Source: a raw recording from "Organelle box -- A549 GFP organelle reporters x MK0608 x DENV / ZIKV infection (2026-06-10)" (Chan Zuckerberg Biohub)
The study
Live A549 human lung adenocarcinoma cells carry one GFP organelle marker and one mCherry virus reporter. They are filmed with or without dengue or Zika virus, and with MK-0608, an inhibitor of viral genome replication, or its solvent DMSO.

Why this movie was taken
It is one of 16 fields from well D5 (Zika virus, 30 µM MK-0608), to be compared with infected DMSO and uninfected wells; it was not chosen for what it shows. Top left: GFP-TOMM20, mitochondrial outer membrane. Top right: label-free phase, one plane. Bottom left: mCherry pAL17, a Zika translocation sensor; from general knowledge, such sensors sit in the endoplasmic reticulum and move to the nucleus once cut by the viral protease. Bottom right: merge, GFP green, mCherry magenta. Four frames, at 0, 6, 12 and 18 h after the first; filming began a few hours after virus was added, dose not given. 0.352 µm per pixel. Spinning-disk confocal; GFP is a maximum projection that may miss some depth. Fluorescence is reduced in size, gamma 0.7, and can saturate. No bleaching, drift or focus correction. Cells can move, divide or detach unseen between frames; fields of one well may overlap.

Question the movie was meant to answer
With virus and MK-0608 present, where is the sensor signal over time, and do the mitochondria change in shape or arrangement?

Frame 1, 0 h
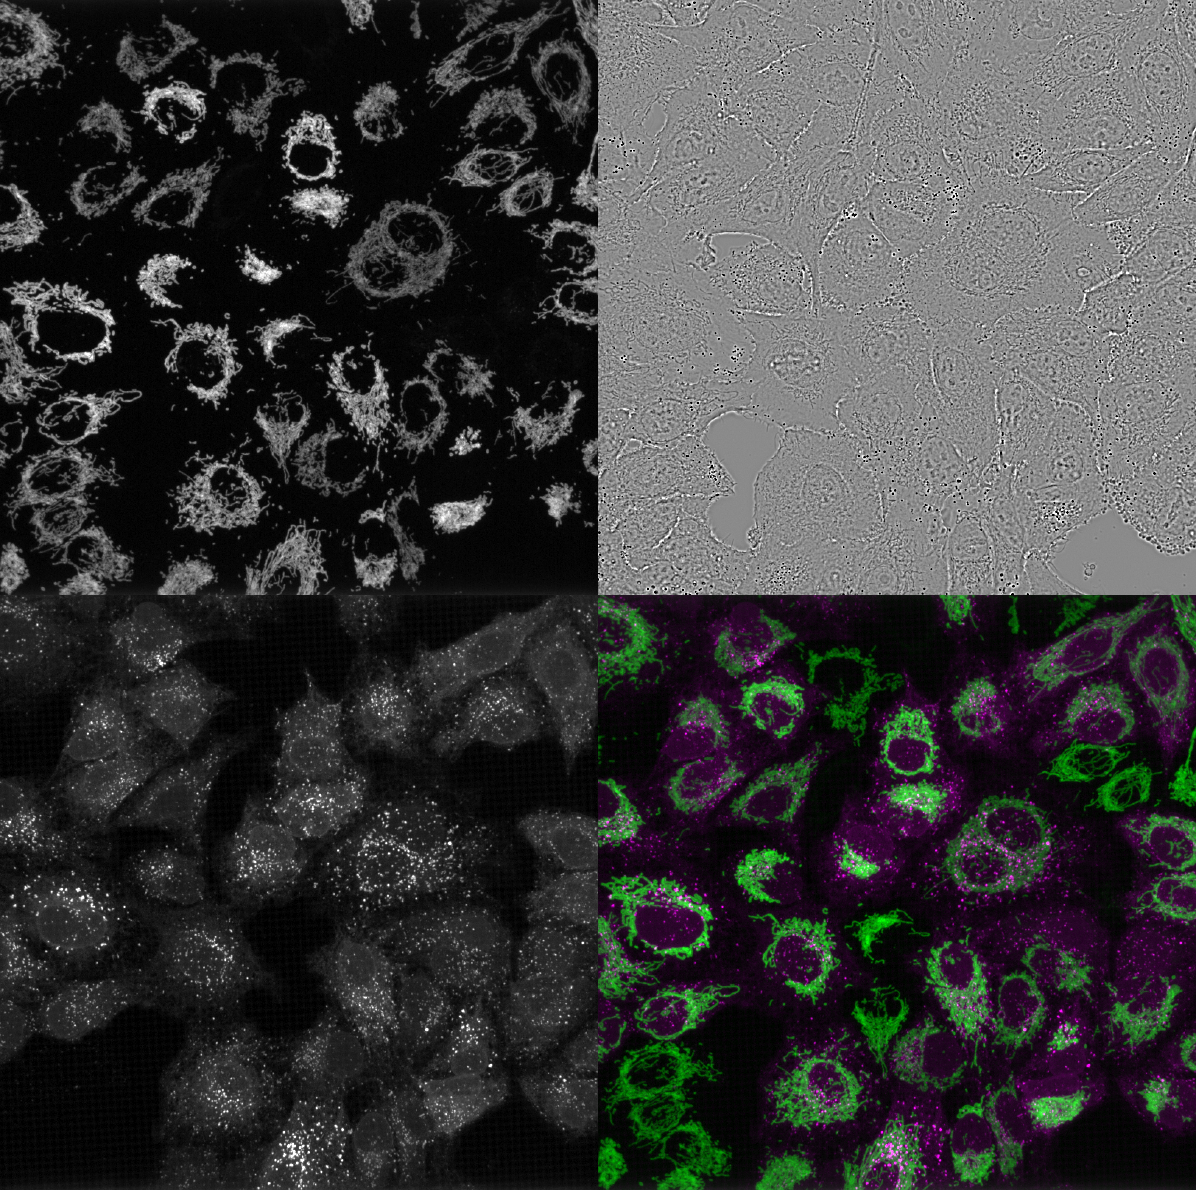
These A549 lung epithelial cells have been exposed to Zika virus, whose RNA genome is translated at the endoplasmic reticulum into a polyprotein that is cut partly by the viral NS2B-NS3 protease. Cleavage of the pAL17 sensor should free mCherry to enter the nucleus, so nuclear gain would report protease activity. MK-0608, a nucleoside analogue, blocks the viral polymerase; incoming genomes could still be translated, but without amplification little protease should accumulate. GFP-TOMM20 shows whether the mitochondria, which continually fuse, divide and travel on microtubules, are remodelled meanwhile; in other work, flaviviruses alter this balance.

At this point the cells look healthy: they are spread in a nearly confluent sheet with visible nucleoli. Their mitochondria are mostly threads and short tubules, ringing the nucleus in many cells and gathered to one side in others, and one large cell appears to have two nuclei within a single network. The sensor is a faint cytoplasmic haze plus bright puncta, probably lysosomal mCherry or aggregates, and several cells with labelled mitochondria have almost none. Some nuclei already carry sensor signal about as strong as their cytoplasm, so translocation must be judged as a rise above this baseline. Nothing here yet distinguishes infected from uninfected cells.

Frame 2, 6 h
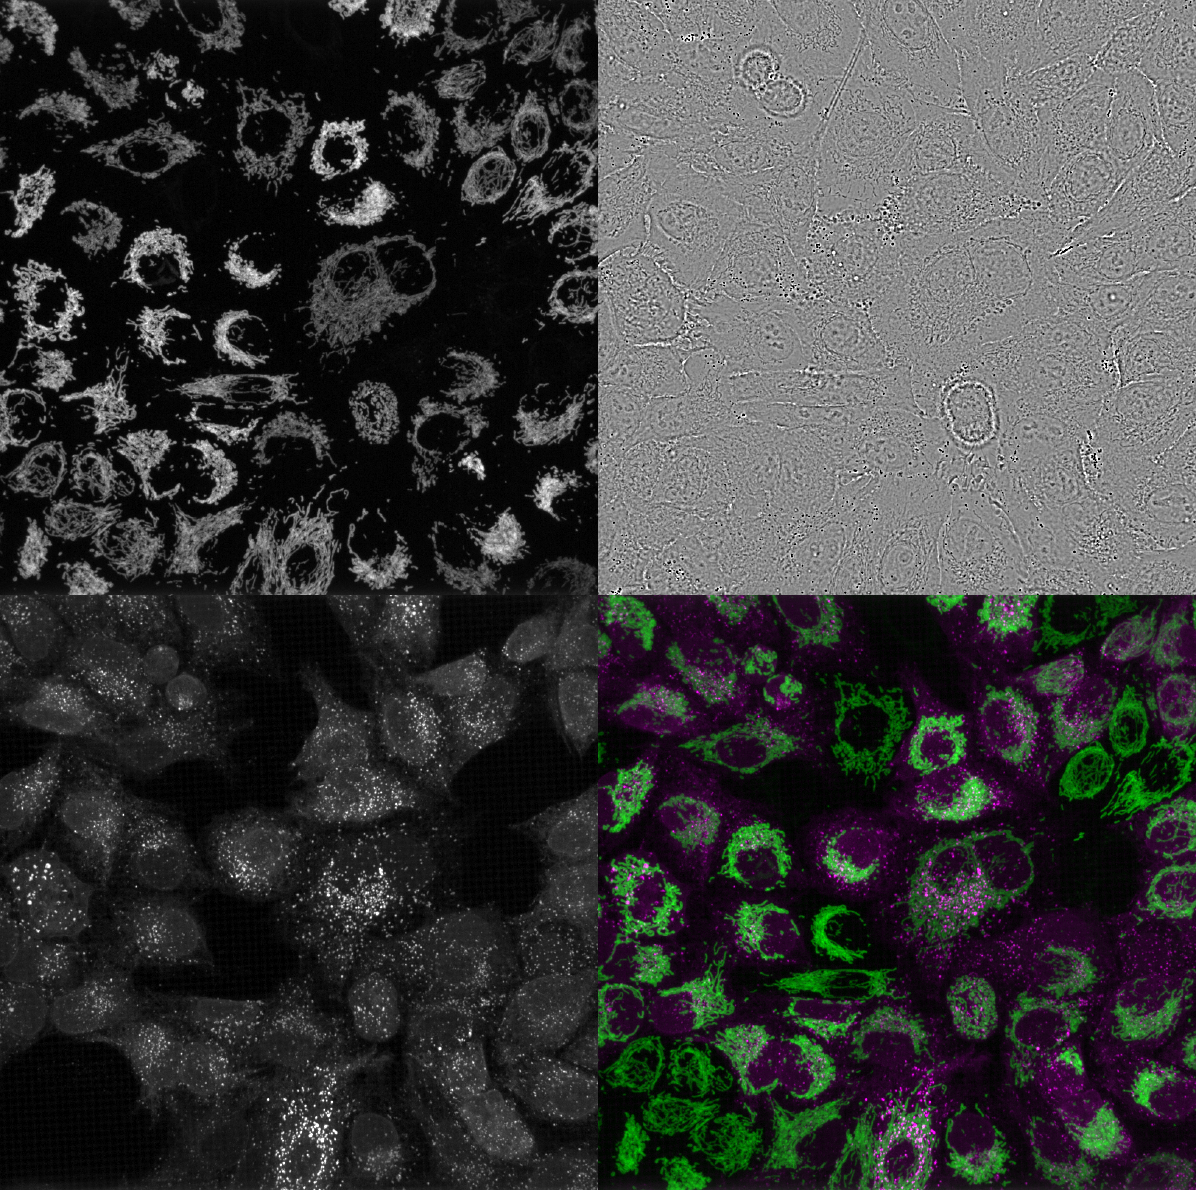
The cells are still growing: gaps in the sheet have closed as cells spread, moved in and probably divided, and some look to be dividing now. Two small rounded cells touch, each with its own cluster of TOMM20-labelled mitochondria, as expected of daughters just after division. Elsewhere a rounded cell has short, separate mitochondria scattered throughout it. In other cells, mitotic CDK1 activates the fission protein Drp1, helping share mitochondria between daughters, so this fragmentation is more likely mitotic than viral, although early rounding from stress is possible. Flat cells still have threads and tubules.

In the large binucleate cell, mitochondria have gathered to one side of the nuclei, and sensor puncta crowd the same region, probably drawn together along microtubules toward the centrosome.

Nuclear sensor signal shows no clear rise above the cytoplasm. That fits MK-0608 limiting viral protease, but also uninfected cells or too little time; rounded cells, whose nuclear envelope may have broken down, cannot be scored.

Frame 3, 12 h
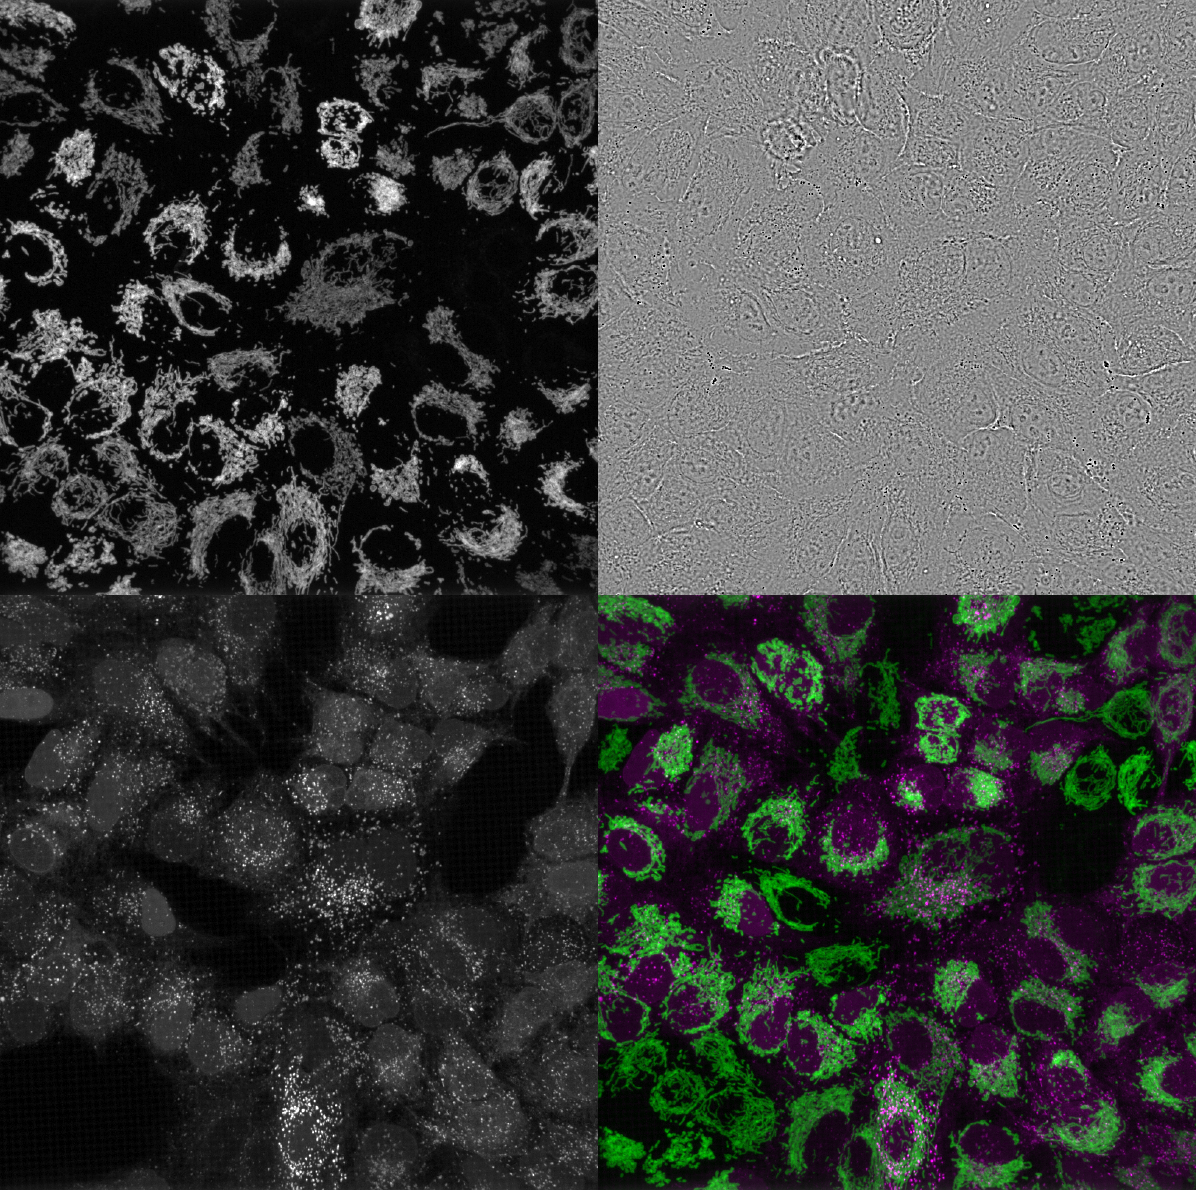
The cells are still dividing and keep a largely tubular mitochondrial network, while the first nuclei begin to take up sensor. Where one strongly labelled cell had a ring of mitochondria, two compact TOMM20-labelled cells now lie side by side, probably its daughters. The earlier rounded cell with scattered mitochondria is gone, and flat cells occupy its neighbourhood; this fits completed mitosis, although its daughters cannot be traced. Another compact cell, close to where the touching rounded pair had been, now has coarse, clumped mitochondria; it could be just out of mitosis or stressed. The binucleate cell keeps its one-sided mitochondria and sensor puncta, so that arrangement is lasting. The cell with the heaviest puncta still has long threads, so this load has not fragmented its mitochondria.

Most nuclei still show no clear sensor gain, but at least three smooth, nucleus-shaped profiles are now brighter than the surrounding cytoplasm, two of them about threefold. The sampled uninfected fields, with or without MK-0608, show no such flat, bright nuclei at this time, so division or drug alone is an unlikely cause; viral protease, from incoming genomes or from replication escaping MK-0608, is more likely. In infected fields given only DMSO, more than twenty nuclei per field are already bright, which fits MK-0608 holding protease down so far.

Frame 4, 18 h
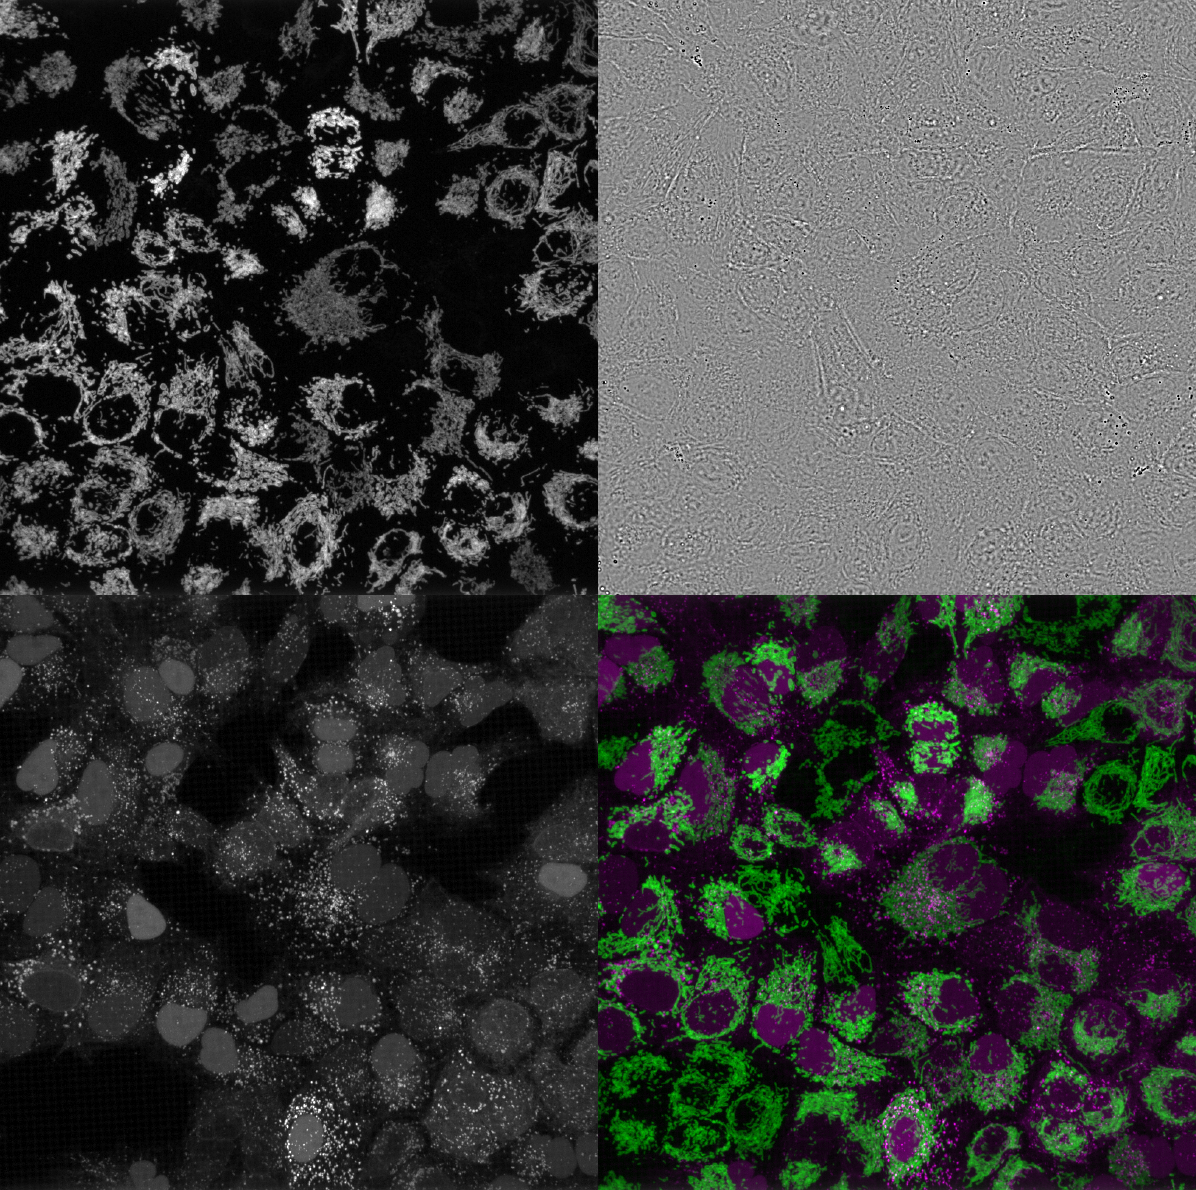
Sensor mCherry is now gathering in the nuclei of many cells, so viral protease has probably become active despite MK-0608. Roughly fifteen or more smooth nuclei outshine their cytoplasm, including a brighter one where a candidate lay at 12 h, both nuclei of the paired, probable daughter cells, both nuclei of the binucleate cell, and the nucleus of the heavily punctate cell, previously inconspicuous. Spread across flat cells, this is not a mitotic effect. The sampled uninfected fields show no comparable gain over the same hours, with or without drug, which argues against slow virus-independent cleavage or build-up of free mCherry. Infected DMSO fields had reached this state by 12 h and now have more bright nuclei, so MK-0608 seems to delay and reduce the response rather than abolish it. That is plausible near 30 µM, since its reported half-effective doses against flaviviruses are about 5 to 15 µM [PMC4862633].

Mitochondria have also shortened, modestly across the field (branches about a tenth shorter than at 12 h) and more clearly in some cells: the binucleate cell's network looks more granular, and the punctate cell's long threads have given way to shorter tubules. Fission probably outpaces fusion. Cells almost without sensor shorten too, so sensor load is not required. Uninfected DMSO cells shorten by a similar small amount, so crowding, culture time or light stress may explain it, and it cannot be assigned to virus. Some cells keep long tubules, and the sheet shows no widespread rounding or loss.

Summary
These A549 cells carry a sensor thought to sit at the endoplasmic reticulum, where Zika virus translates its polyprotein. Cutting by NS2B-NS3 should free mCherry to enter the nucleus, as in a similar published flavivirus reporter [PMC9640912], while MK-0608 should limit protease by blocking genome amplification. At 0 h the cells had mostly tubular mitochondria and sensor in cytoplasmic haze and puncta, with some nuclei already matching their cytoplasm. By 6 h the sheet had filled its gaps. A touching pair of small rounded cells and a rounded cell with scattered mitochondria suggested division, and a binucleate cell had gathered mitochondria and puncta on one side. By 12 h two compact, probable daughter cells lay where one strongly labelled cell had been, and at least three nuclei outshone their cytoplasm. By 18 h about fifteen or more did, and mitochondria were modestly shorter across the field and more granular in some cells, although some tubules remained. The sheet stayed largely intact, so infection caused no widespread cell loss within 18 h.

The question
The sensor is mainly cytoplasmic and punctate at 0 and 6 h, becomes nuclear in at least three cells at 12 h, and is nuclear in many at 18 h, while puncta persist; a second field of the well behaves similarly at 18 h. The sampled uninfected fields, one with MK-0608 and one with DMSO, show no comparable gain through 18 h, so the change goes with virus and most likely reports protease. Two infected DMSO fields have a few bright nuclei by 6 h and more than twenty each by 12 h, so MK-0608 appears to delay and reduce translocation without preventing it. Mitochondria stay largely tubular through 12 h apart from rounded or compact cells, then shorten by roughly a tenth at 18 h. Uninfected DMSO cells show a similar small shift, so the movie gives no evidence that virus or drug reshapes the mitochondria. These comparisons rest on one well per condition and few fields, and cell density differs between them. All fields should be scored by nuclear-to-cytoplasmic ratio, with replicate wells.

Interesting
1. Nuclear sensor gain is uneven: at 18 h some nuclei are bright while neighbours stay dim, and infected DMSO fields also keep dim nuclei. This could reflect differing infection, drug escape or sensor expression. The unevenness is clear, its cause is not. Staining the same cells for NS3 and viral RNA, and testing a protease-dead virus replicon or uncleavable sensor, would help.

2. Both nuclei of the probable daughter pair have sensor signal at 18 h. Sisters may inherit viral RNA, protease or sensor level together. Confidence is low, from one pair whose division was not seen. Frequent imaging could compare sisters with unrelated neighbours.

3. The binucleate cell keeps mitochondria and puncta on one side of its nuclei from 6 to 18 h, and both nuclei gain sensor together by 18 h, as expected if they share one cytoplasm. Mitochondria and puncta may share microtubule-based transport, and the puncta may be lysosomes. The persistence is clear, the mechanism a guess. Uninfected cells also often have mitochondria and puncta gathered beside the nucleus, so virus is not required. LAMP1 and centrosome staining, then brief nocodazole, would test the transport idea.

